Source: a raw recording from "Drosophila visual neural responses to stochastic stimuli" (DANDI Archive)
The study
The authors altered ion channel expression in single neuron types of the fly's motion-detection circuit, to ask how the timing of excitatory and inhibitory inputs relates to the speed tuning of the direction-selective T4 (light edges) and T5 (dark edges) cells. Mi1 is one of the excitatory medulla inputs to T4.

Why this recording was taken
It is one of many two-photon recordings of optic lobe neurons in living flies during visual stimulation. This one is a female control with no manipulation listed (Mi1_GC6f); other flies in the set carry channel manipulations in Mi1. Single panel: GCaMP6f fluorescence in Mi1 neurons, brighter as calcium rises (930 nm excitation). The clip covers raw frames 7901-8680 of 10105, 4 averaged per movie frame (about 0.31 s each), 0 to 59.69 s at the stated 13 Hz; the series header says 3 Hz, taken as an error. Averaging hides faster changes. The stimulus during the clip is not stored, and no scale is recorded. Stored frames appear already motion-corrected; 1 px smoothing, fixed contrast, gamma 0.9, enlarged 2x; the view may be rotated or mirrored. Horizontal stripes or uniform flicker are probably stray stimulus light. No structure is labelled. The clip was not chosen for its content and may be uneventful.

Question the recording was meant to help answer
How does calcium in Mi1 neurons of control flies change over time during visual stimulation?

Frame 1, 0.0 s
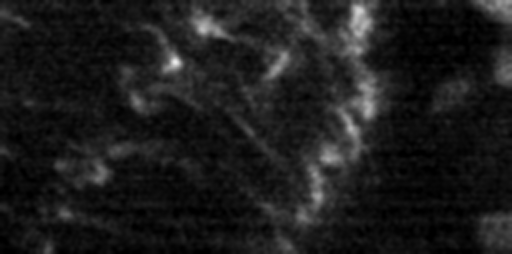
Mi1 neurons relay brightness increases through the fly's medulla, with roughly one cell per visual column. From other work, each Mi1 has a cell body in the outer cortex and a neurite that crosses the medulla, branching mainly in layers M1, M5 and M9-10. Light hyperpolarizes L1, which reduces its glutamatergic inhibition of Mi1. Mi1 then depolarizes, calcium enters, and its M10 terminals release acetylcholine onto T4 dendrites. The timing of this excitation relative to other inputs helps set T4's speed tuning. This unmanipulated female gives the baseline against which channel-altered Mi1 cells can be compared.

The frame fits that anatomy. Dim, rounded profiles beyond the continuous bright band are probably somata, which would make the band the M1 arbors. Thin oblique processes lead inward to separate clumps, probably M5 arbors and, farthest from the somata, M9-10 terminals such as the curled one in the close-up. The optical plane cuts columns obliquely, so few cells can be followed from end to end.

GCaMP6f is brighter in the arbors than in the somata, but one frame cannot separate calcium from reporter density or focus. Whether any cell is responding to light now is therefore undetermined; changes from this starting level will be the evidence.

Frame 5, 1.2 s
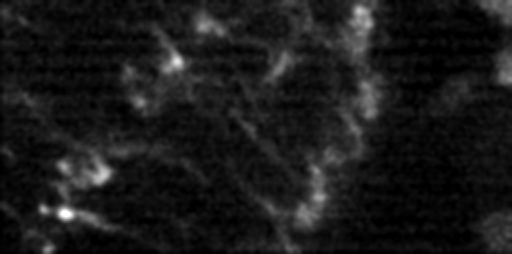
Calcium falls across the outer Mi1 arbors while a few neighbouring inner processes load. The M1 arbors lose a fifth to a third of their signal, almost all by 0.6 s, and an inner clump farther along drops by more than a third before partly recovering. This suits L1 inhibition returning to those columns, with pumps clearing calcium once entry stops.

Near the innermost edge the change is opposite. After 0.6 s a small bouton goes from barely visible to the brightest structure in view by 1.2 s, the thin neurite joined to it lights up, and the curled, ring-shaped terminal beside it doubles. Neighbours moving in opposite directions rule out a change in overall excitation light, and the active structures keep their positions, which favours calcium entry.

The cause is open. Stray light stays nearly constant during the flare, so nothing shows that a brightening drove it; a local stimulus or spontaneous activity are both possible. A soma at the cortex edge also dips at 0.6 s and returns, so a brief tissue movement probably exaggerates the contrast.

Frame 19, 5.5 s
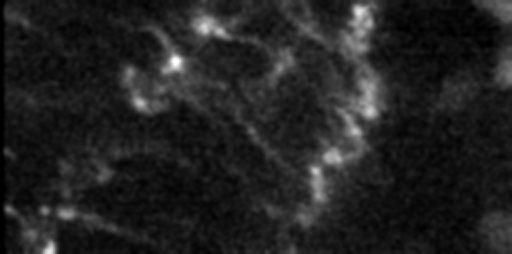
Calcium rises abruptly through M1, the probable M5 arbor, the inner clump and the hooked terminal at 5.5 s, after about four seconds of low signal. Before that M1 sinks slowly. The inner bouton that flared at 1.2 s dips at 1.8 s but returns brighter by 2.2 s and stays strong, though unsteady, to 4.6 s, so calcium must be entering it repeatedly. The ring-shaped terminal beside it fluctuates and then dims. A second bouton, next to the hooked terminal, climbs from about 4.0 s, ahead of M1.

The stray light offers a partial view of the stimulus. It is even and striped until about 4.6 s, halves by 5.2 s, then more than triples at 5.5 s. M1 gains a third to over a half in that single 0.3 s step, two to three times the gain of the background, so light spill alone cannot explain it. A brightening screen probably hyperpolarizes L1 and releases Mi1 from inhibition, the ON response known for this cell.

Outer and inner arbors rise together, as expected when depolarization spreads through whole Mi1 cells. Thin processes also appear and disappear, so a slight tilt may contribute to the changes in the bouton and ring-shaped terminal.

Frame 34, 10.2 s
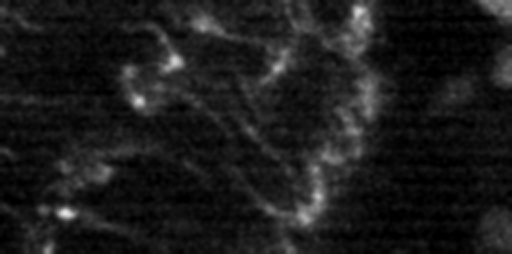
Calcium stays high in most Mi1 arbors for almost 5 s and then begins to fall. M1, the hooked terminal, the inner clump and the probable M5 arbor remain bright from 5.5 to 9.8 s, dipping together near 6.2 and 7.1 s and peaking near 6.8 and 8.9 s. By 10.2 s M1, the hooked terminal and the clump have each lost a fifth to a third of their signal.

The background light dips and rises at much the same times, after being even before 5 s, and becomes even and striped again as the arbors fall. The screen is therefore probably flickering, and each brightening renews calcium entry before GCaMP6f has decayed. Some of every rise is stray light, but the arbors change far more than the dark tissue around them.

The small bouton that flared early follows another course. It fades between 6.5 and 7.4 s, stays mostly dim, then doubles by 10.2 s as the others fall; the bouton beside the hooked terminal peaks near 7.4 s. These may belong to columns looking at other parts of the screen. The neurite at the end of the M1 band returns only gradually, however, so slow movement through the plane is an alternative.

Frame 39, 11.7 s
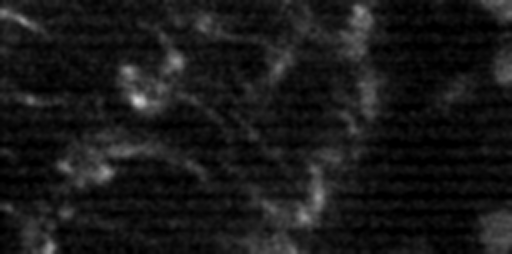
Calcium ebbs through Mi1's outer arbors and several of its inner terminals together. M1 dims steadily from 10.2 to 11.7 s, most of all mid-band, while the inner clump and the probable M5 arbor lose about a third and the hooked terminal about a quarter. The small inner bouton falls unevenly to less than half its level at 10.2 s. Only the bouton beside the hooked terminal gains, and the ring-shaped terminal is unsteady and ends slightly brighter.

Stray light is now constant and striped, which suggests an unchanging screen. Without new brightenings L1 inhibition probably returns, calcium entry stops, and pumps clear the residue; the slow decline mixes that clearance with GCaMP6f's own decay.

A shared fall in outer and inner arbors is what a whole-cell response predicts: in other flies, Mi1 calcium responds to light in M1, M5 and M9-10 (PMC6845231). The exceptions probably belong to other columns. Neurites once traceable from M1 also break into fragments, so a slight tilt may contribute to those exceptions.

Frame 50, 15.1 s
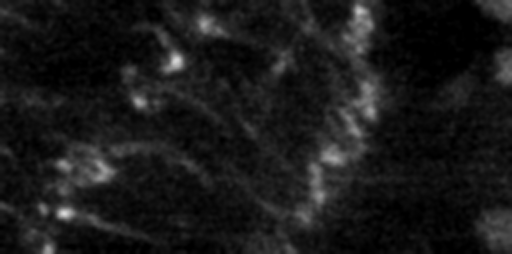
Calcium rises in two separate events: first in a few inner arbors, then across M1. The ring-shaped terminal dims at 12.3 s, builds from 12.9 s, peaks near 14.5 s and is falling by 15.1 s. The small bouton beside it is near background until 13.5 s and the brightest structure by 14.5 s, as its attached neurite lights up. M1 stays low until 14.8 s, then brightens by a quarter to well over a half within one averaged frame.

The bouton and neurite probably share one Mi1 cell. Stray light is constant during their flare, so a screen-wide brightening did not drive it; a local stimulus, spontaneous activity or a focus shift could have. The later M1 rise probably reflects other columns being recruited rather than a signal travelling outward, since depolarization should cross a Mi1 cell much faster than this.

M1's rise is better tied to the stimulus. It comes as the stripes vanish, about 10 s after the previous such rise, and probably marks the return of a changing screen that lifts L1 inhibition. M1 also looks crisper and some inner neurites disappear, so a slight focus shift may add to it.

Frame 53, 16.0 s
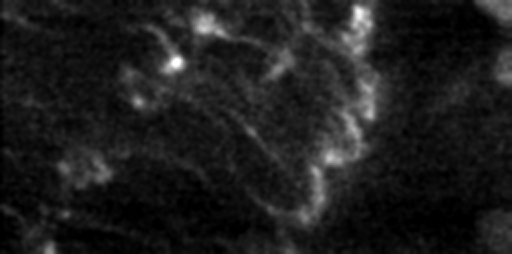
Calcium climbs together in M1, the probable M5 arbor, the hooked terminal and the inner clump, while a separate inner group loses it. M1 and the hooked terminal gain about another third from 15.1 to 16.0 s, and the clump and M5 arbor well over half, mostly by 15.7 s. The clump's neurite brightens with them and can be followed to the M5 arbor. If these are one Mi1, its layers are filling together, as expected when depolarization spreads through the whole cell. The stray light has become uneven, so the screen is probably changing again and repeatedly lifting L1 inhibition.

The bouton that had just flared fades stepwise and is nearly at background by 16.0 s. Its neurite fades with it, as do the ring-shaped terminal beside it and the curved neurite leading there. A drop within a second suits calcium entry stopping and GCaMP6f unbinding in columns with different drive. Several thin neurites near M1 sharpen as these vanish, however, so a slight tilt in focus could exaggerate the exchange.

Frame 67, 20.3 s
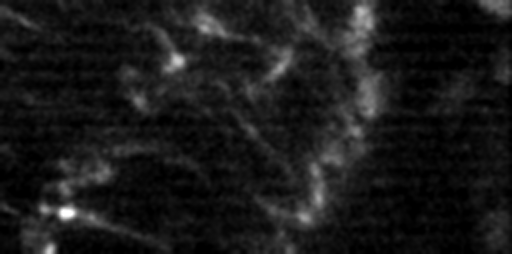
Calcium stays high in M1, the hooked terminal and the inner clump for nearly 5 s, then falls in all three together. They climb to about 18.5 s and hold to 19.7 s under fluctuating stray light; by 20.3 s each has lost about a third of its signal as the light becomes even and stripes return. The previous bright phase had the same length and the same ending. Probably the changing screen keeps renewing calcium entry, and L1 inhibition prevails once the screen stops changing.

One inner bouton runs the other way. It builds slowly and unevenly from 16.0 to 19.7 s, then jumps by 20.3 s as its neurite and a small adjoining varicosity light up. The ring-shaped terminal beside it nearly disappears from 18.2 to 19.7 s and returns with that jump.

The slow climb in a fixed bouton probably reflects calcium entry outpacing clearance in a column with different drive. The last step is harder to assign, because the ring returns showing a different part of its outline; movement of these processes into the plane probably contributes.

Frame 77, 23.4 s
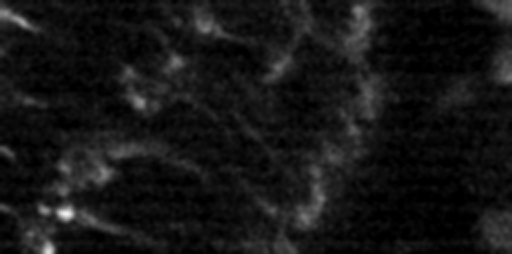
Calcium builds and then falls in the lobed, ring-shaped inner terminal while M1 keeps ebbing. The terminal is faint until 20.9 s, roughly doubles by 22.5 s, holds at 22.8 s and is clearly dimmer by 23.4 s. The bouton beside it stays bright but unsteady, highest near 21.5 s and about a fifth lower by 23.4 s. The two therefore probably have different drive, with clearance overtaking entry in the terminal first.

M1 loses about another third, and the inner clump and hooked terminal fall too, though the hooked terminal rebounds near 20.9 s before reaching its low at 23.4 s. Stray light remains even and striped. The shared decline fits a screen without new brightenings, so that L1 inhibition holds most Mi1 cells down and pumps clear their calcium.

Nothing in the background light marks a trigger for the lobed terminal. It may see a local change, or fire spontaneously. The arched neurite leading to it brightens over the same period and an edge soma strengthens, so a slow focus shift probably contributes.

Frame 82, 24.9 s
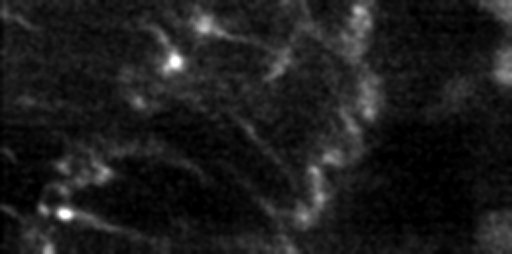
The hooked Mi1 terminal loads with calcium ahead of M1. It recovers partly by 23.7 s, holds to 24.3 s, then nearly doubles at 24.6 s as its neurite lights up. M1 gains only modestly by 24.9 s, while the inner clump begins to rise from 24.3 s. Stray light is still even and striped when the hooked terminal jumps, so a screen-wide brightening did not trigger it. Its column probably receives drive of its own, from a different receptive-field position or from spontaneous activity.

The ring-shaped terminal goes through a second rise, peaking at 24.3 s and falling by 24.9 s. The bouton beside it dips at 24.0 s and otherwise fluctuates at a high level, without a lasting gain. The bouton next to the hooked terminal holds its signal through the hooked terminal's jump and fades afterwards, so a simple focus exchange does not explain that jump.

The last step is weaker evidence. As stripes fade at 24.9 s, M1 sharpens and the arched neurite dims, which could mean a stimulus change, a slight tilt, or both.

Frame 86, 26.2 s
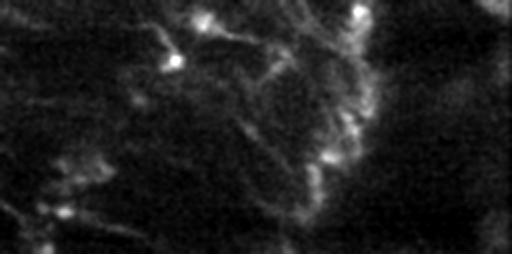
Calcium rises in the M1 band while one inner Mi1 bouton starts to lose it. M1 brightens by about 40% between 24.9 and 25.2 s, slips back by 25.8 s and is strong again by 26.2 s; the inner clump and probable M5 arbor follow the same course. This is a third such rise about 10 s apart. The background light drops during the slip and recovers with M1's second rise. Probably darkening lets L1 inhibition return for a moment, and brightening lifts it again, as expected of an ON cell.

The bouton stays bright through 25.8 s, then dims with its small adjoining varicosity. Bouton and M1 are thus bright together for a while, which suits columns with overlapping but different drive. The bouton's decline would then reflect reduced calcium entry and ongoing clearance.

The last step is less secure. A soma at the cortex edge loses half its signal over the interval and the arched neurite stays faint. Thick somata rarely dim this way through activity alone, so tissue movement probably contributes to the bouton's fall.

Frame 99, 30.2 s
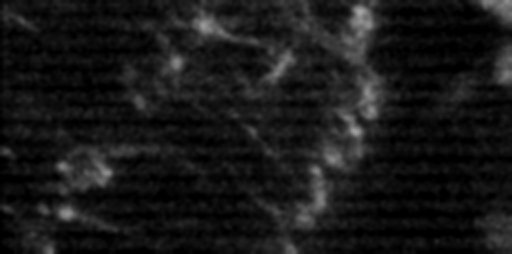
Calcium stays high in M1, the hooked terminal and the inner clump until 28.9 s, then falls in all of them. M1 loses over a third of its signal and the hooked terminal about half by 30.2 s. The background light drops well below its steady level at 29.2 s, as the decline begins, and is even and striped by 30.2 s. Probably the screen darkens and then stops changing, so L1 inhibition returns across many columns at once and clearance takes over. M1 therefore starts to dim before the stripes show. This bright phase, like those before it, lasts about 5 s.

The inner bouton and its small adjoining varicosity swing widely, from lows near 28.0 s to a peak at 28.3 s, and then fall with the rest. The ring-shaped terminal beside it is highest between 26.8 and 27.4 s, fades to its weakest near 29.2 s and partly recovers by 30.2 s. These terminals probably receive drive of their own. An edge soma and the arched neurite strengthen as the arbors fade, however, so movement, perhaps itself stimulus-evoked, probably contributes.

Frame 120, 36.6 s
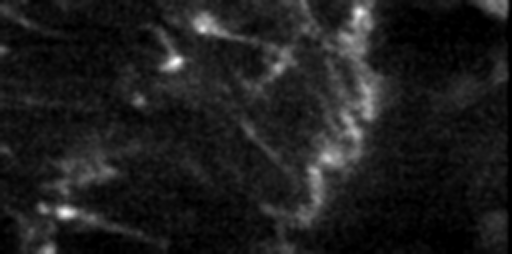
Calcium signal ebbs and then returns across M1, the inner clump and the probable M5 arbor. They fade together and stay low from about 32 to 34.8 s, then jump at 35.1 s, when parts of M1 and the clump gain about 70% in one averaged frame. M1 and the clump slip back at 35.4 s and rebuild to 36.6 s. The shared course of outer arbors, clump and connecting neurite fits depolarization reaching all layers of a Mi1 cell.

Stray light is even and striped through the low. It rises at 35.1 s, falls far below that level at 35.4-35.7 s and climbs again by 36.6 s. M1 thus follows light up and down, as expected if brightening lifts L1 inhibition. The stripes seem to mark a constant screen rather than a bright one, so weak M1 beneath them is not odd for an ON cell.

The hooked terminal makes a small rise at 32.3 s, while M1 is low. The inner bouton almost vanishes near 33.2 s, recovers unevenly from 34.5 s, then flares with its neurite. The ring-shaped terminal, arched neurite and edge somata fade from 35.1 s on, so some tissue movement accompanies the M1 response.

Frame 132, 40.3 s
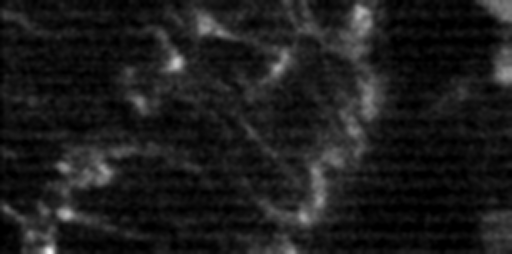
Calcium stays high in M1, the hooked terminal and the inner clump for most of the interval and falls in all three at its end. They are bright to 39.7 s under fluctuating light, ease at 40.0 s and are clearly dimmer at 40.3 s, as the background becomes even and stripes return about 10 s after the last time. Again the bright phase lasts about 5 s, probably the time for which a changing screen keeps lifting L1 inhibition.

The inner bouton follows a different course. It peaks near 37.8 s, is still strong at 38.8 s, halves by 39.7 s with its neurite and adjoining varicosity, and rebounds at 40.0 s just as the others begin to drop. The ring-shaped terminal doubles by 37.8 s and largely holds. Bouton and ring are bright together for a time, so a simple focus exchange does not explain the order; calcium entry probably starts and stops at different times in neighbouring columns.

The edge soma and arched neurite emerge gradually before the stripes return. Slow tissue movement therefore probably contributes to the inner changes, but it does not match the timing of M1's drop.

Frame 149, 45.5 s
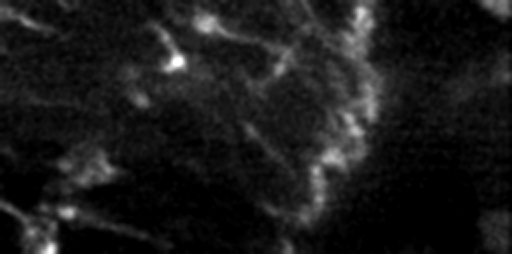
Mi1 columns regain calcium in sequence, with the hooked inner terminal well ahead of M1. M1 and the probable M5 arbor dim further from 40.3 to about 42 s and stay low. The hooked terminal is at its lowest at 41.2 s, flashes at 41.5-41.8 s, slips back, then becomes intense with its neurite by 43.7 s and stays bright. Stray light is even and striped at that time. As at 24.6 s, this column loads without a visible screen-wide brightening, so it probably has drive of its own.

The inner bouton and its neurite are also strong while M1 is low. The bouton doubles at 40.9 s and stays bright, though unsteady, until 44.9 s, so calcium must keep entering; it fades as M1 recovers.

M1, the inner clump and its probable M5 partner recover between 44.6 and 45.5 s as the stripes vanish, again about 10 s after the previous recovery. An edge soma and the arched neurite weaken by 44.6 s, while M1 is still low. Movement therefore precedes M1's recovery rather than matching it, which favours a stimulus-locked release from L1 inhibition.

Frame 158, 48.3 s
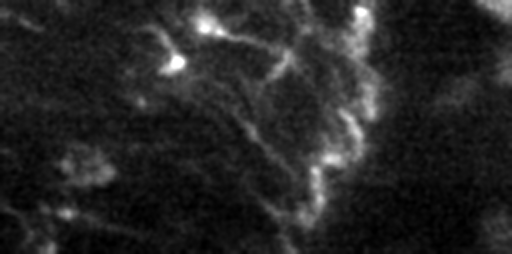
Calcium climbs and stays high in much of the Mi1 population while one inner terminal loses its signal. M1, the inner clump and the hooked terminal all dip at 45.8 s, when the background light drops to about half its steady level, then rebuild by 46.5 s and remain bright to 48.3 s. A dip with darkening and recovery with light suit an ON cell released from L1 inhibition by each brightening. In other flies Mi1 responds to a light step transiently, decaying to a plateau within 2 s (PMC6845231). The sustained signal here probably reflects repeated drive from a fluctuating screen.

The inner clump is strongest at 48.3 s. Its neurite and probable M5 arbor, weak at 45.8 s, brighten with it, again as expected of one depolarized Mi1.

The innermost terminal and its incoming neurite instead drop sharply by 46.2 s and stay dim, perhaps because L1 inhibition returns to that column. The small bouton and its neurite fluctuate at a lower level than before. Elsewhere an oblique neurite becomes traceable over a longer course and one edge soma strengthens, so a slight tilt probably exaggerates these losses.

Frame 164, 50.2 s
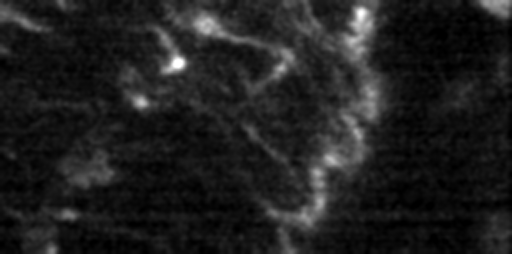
Calcium probably drops in one group of inner Mi1 arbors while the rest of the population stays loaded. The broad, lobed terminal and the small varicosity near it fade together from 48.6 to 49.8 s, until the varicosity is almost gone. M1, the hooked terminal and its neurite hold most of their signal over that time. A decline over about a second suits L1 inhibition returning to those columns, with clearance and GCaMP6f decay setting the pace. A separate bouton nearer the hooked terminal climbs gradually, probably because its column is driven at another phase.

The last step is less secure. By 50.2 s the lobed terminal and varicosity rebound with altered outlines, a soma at the cortex edge nearly vanishes and a distant inner process strengthens, all of which suggest tissue movement. M1 also dims then, as stripes strengthen again about 10 s after the last time. This fits the stimulus-locked pattern, but movement may contribute here too.

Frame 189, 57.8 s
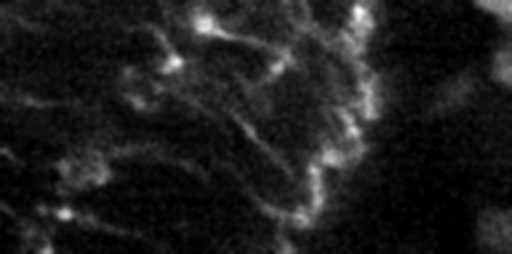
Calcium returns to the M1 arbors in a sixth rise, while some inner Mi1 terminals keep their own timing. M1 sinks to a low between about 54 and 54.8 s, shallower than its earlier lows, steps up at 55.1-55.4 s as the stripes vanish, and stays bright. The inner clump dips and recovers alongside it and its probable M5 arbor follows more weakly, again as expected if depolarization spreads through whole cells. The rise comes about 10 s after the previous one, so a changing screen has probably returned and is lifting L1 inhibition.

The hooked terminal is instead intense through M1's low and eases only near 57.5 s, while M1 holds, so its column probably has additional drive. A bouton near it is bright from about 51.4 to 52.3 s and has lost much of its signal by 55.4 s, probably as calcium entry stops there.

By 57.2-57.8 s edge somata are prominent while M1 remains bright. That breaks their earlier link with weak M1, so movement alone cannot set M1's rhythm. The small inner bouton flares late with its neurite; focus may exaggerate that rise.

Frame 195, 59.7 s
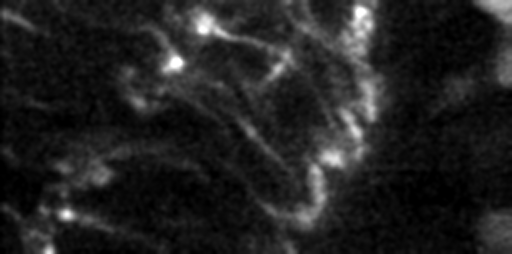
Calcium keeps climbing in M1 and the inner clump as the clip ends. M1 gains about a sixth to a quarter along its upper band and the clump peaks at 59.4 s, with the hooked terminal and probable M5 arbor also high, extending M1's bright phase to almost 5 s. Because GCaMP6f would decay sooner, calcium entry is probably being renewed by a fluctuating screen that keeps lifting L1 inhibition.

The small bouton dips at 58.2 s, brightens by 58.5 s with its neurite and then stays strong, so this column is probably loaded at the same time as M1 here. The ring-shaped terminal dims between 58.2 and 58.8 s, but a distant inner process appears at about the same time, so a slight tilt may contribute.

Over the minute, this control fly's M1 calcium alternates every 10 s between about 5 s low and 5 s high. The low phases coincide with even, striped background light and the high phases with fluctuating light. This supports a stimulus-locked ON response shared by outer arbors and several inner terminals, with other inner terminals following their own timing. Without the stimulus record, exact latency cannot be assigned.

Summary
Mi1 cells carry light-increase signals through the medulla. From other work, light lifts L1's glutamatergic inhibition, Mi1 depolarizes, calcium enters, and its terminals excite T4 (PMC6845231, PMC5435463). The layers named here are inferred from Mi1 anatomy.

In this control female, calcium in the probable M1 band alternates every 10 s between about 5 s low and 5 s high. It rises at 5.5, 15.1, 25.2, 35.1, 45.2 and 55.1 s, often within one averaged frame, and falls near 10, 20, 30, 40 and more weakly 50 s. Above background, M1's upper and middle arbors average 1.5 to 1.9 times brighter in the high phases. The probable M5 arbor, the inner clump and, less tightly, the hooked terminal follow the same rhythm. Other inner terminals do not: the small bouton is strong at 2-5, 20-26 and 41-45 s, and the ring-shaped terminal is on average weaker when M1 is bright. Edge somata also dim somewhat in most high phases, so tissue movement probably contributes to those opposite changes.

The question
The movie answers this in part. Mi1 calcium follows a regular cycle shared by outer and inner arbors, best seen at 5.2 to 5.5, 34.8 to 35.1 and 54.8 to 55.4 s. Stray light gives a partial view of the stimulus: it is even and striped in the low phases and fluctuates in the high ones, so the screen probably alternates between constant and changing. In the high phases the upper M1 arbors, the clump and the hooked terminal tend to brighten about 0.3 s after the background does, and M1 dips when it darkens, at 35.4 and 45.8 s. This supports an ON response, though mid-band M1 shows no clear 0.3 s lag.

Companion control flies agree. Two show the same 10 s alternation, with both arbor layers rising together. A third, shown flashes, brightens at light onset and is largely back down about a second later while the light is still on. Exact latency and speed tuning cannot be read, averaging hides fast changes, and movement contaminates amplitudes. No channel-altered fly was compared here.

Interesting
First, the hooked terminal sometimes loads while M1 is low and the stray light even: it jumps at 24.6 and 43.7 s and stays intense from 50 to 55 s. It probably has drive of its own, perhaps from a different receptive-field position; I am fairly sure the timing differs, less sure why. Mapping receptive fields with small flashes or noise would test this.

Second, the inner clump, its neurite and a probable M5 arbor rise and fall together throughout, and the neurite is clear at 48.3 and 59.7 s. They may be one Mi1 whose compartments share depolarization. I am fairly confident of the link, but a common stimulus or shared focus could mimic the coupling; single-cell labelling with a calcium-independent red marker, imaged in fast volumes, would separate these.

Third, M1 stays high for about 5 s in every complete cycle, although Mi1 responses to light steps are transient, decaying to a plateau within 2 s in other flies (PMC6845231). The fluctuating background makes repeated drive by a changing screen the likeliest reason, with moderate confidence. Voltage imaging during recorded steps and flicker would distinguish sustained depolarization from fused transients.

